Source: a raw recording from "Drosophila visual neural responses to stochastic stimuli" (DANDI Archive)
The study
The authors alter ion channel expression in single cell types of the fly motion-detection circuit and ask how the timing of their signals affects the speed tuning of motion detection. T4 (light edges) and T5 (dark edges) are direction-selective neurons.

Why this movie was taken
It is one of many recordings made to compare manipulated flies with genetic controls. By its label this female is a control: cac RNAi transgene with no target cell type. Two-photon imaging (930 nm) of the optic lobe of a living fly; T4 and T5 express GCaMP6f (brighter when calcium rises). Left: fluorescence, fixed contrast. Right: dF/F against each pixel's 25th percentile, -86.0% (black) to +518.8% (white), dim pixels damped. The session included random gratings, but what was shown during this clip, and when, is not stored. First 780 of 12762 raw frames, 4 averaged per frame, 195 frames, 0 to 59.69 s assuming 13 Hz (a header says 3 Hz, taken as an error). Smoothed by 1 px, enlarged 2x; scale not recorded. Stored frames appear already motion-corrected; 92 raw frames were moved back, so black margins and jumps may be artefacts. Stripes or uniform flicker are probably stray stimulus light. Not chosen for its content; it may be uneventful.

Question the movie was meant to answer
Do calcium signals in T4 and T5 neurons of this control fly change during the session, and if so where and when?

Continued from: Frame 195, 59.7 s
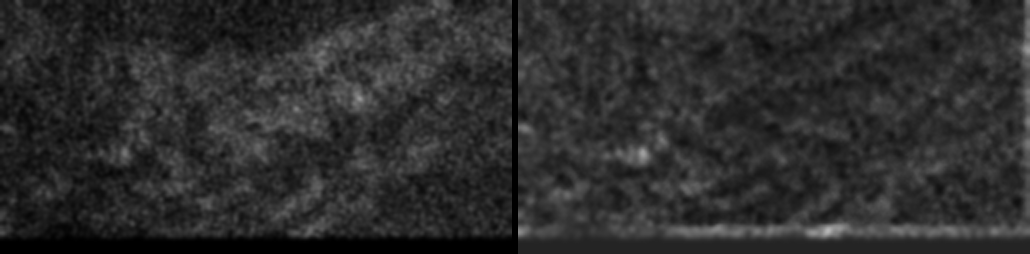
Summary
T4 and T5 neurons each report one direction of edge motion in a small patch of the fly's view. Motion opens their calcium channels and brightens GCaMP6f; clearance dims it again. From other work, their axon terminals form a retinotopic map in the lobula plate, probably the neuropil seen here, with front-to-back, back-to-front, upward and downward motion in four successive layers (PMC5582866).

These terminals spent most of the minute near resting calcium. Brief local rises came between 0 and about 4 s. Four calcium waves then crossed neighbouring terminal groups at 11.4-14.2 s, 23.4-25.8 s, 32.9-35.4 s and 45.2-47.4 s. The first two ran along a mid-band strip from the near end to the far end. The third and fourth ran the opposite way, in a second strip along one border. While one strip was active the other stayed close to baseline. A moving edge driving successive columns, first in one direction and then in the other, is the likeliest cause. A strand on the neuropil's other side was active from 34.5 to about 38 s. Processes along the lower border brightened together near 9, 33.5 and 58 s.

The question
Yes: calcium in this control fly's T4 and T5 neurons changes, locally and repeatedly, mainly in terminals of two parallel strips of the neuropil. The movie answers this well for when and in which strip. The frames from 12.3-13.8 s and 24.6-25.5 s show advance in one direction, and those from 33.2-35.1 s and 45.5-47.1 s advance in the other. The frames at 7.7 and 42.8 s show faint resting fluorescence with almost no dF/F. Sliding tissue cannot explain the advances, although focus shifts may alter their size. Stimulus times are not stored, but two other control flies and two manipulated flies are active at the same times, most of them showing waves, so the activity is almost certainly visually driven. T4 cannot be separated from T5, the assignment to layers is inferred, and one control says nothing about cac knockdown.

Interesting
1. Two strips lying side by side carried waves in opposite directions, and each was nearly silent when the other was active. This is what neighbouring lobula plate layers with opposite preferred directions should do when an edge crosses one way and then back. Fairly sure, though depth and layer markers are missing. Test: log edge direction, and label one layer's T4 and T5 subtype.

2. Each strip was crossed twice, about 12 s apart, and all four waves advanced at similar speed (within about 15%). The pairs may be a light and a dark edge, reported by T4 and then T5 or the reverse. Low to moderate confidence. Test: repeat with GCaMP6f in T4 alone and T5 alone.

3. The strand across the neuropil stayed bright for about 3 s, whereas wave terminals faded within a few tenths of a second, yet it declined almost as fast once it began to fall. Longer drive is more likely than slow clearance. Moderately sure, since position and resting pattern held steady. Test: vary how long the stimulus stays in these receptive fields.

4. The border fibres brightened in nearly the same pattern three times, about 24 s apart. A repeated stimulus exciting incoming axons is likely, but movement accompanied each event. Low to moderate confidence. Test: image with a calcium-insensitive red marker.

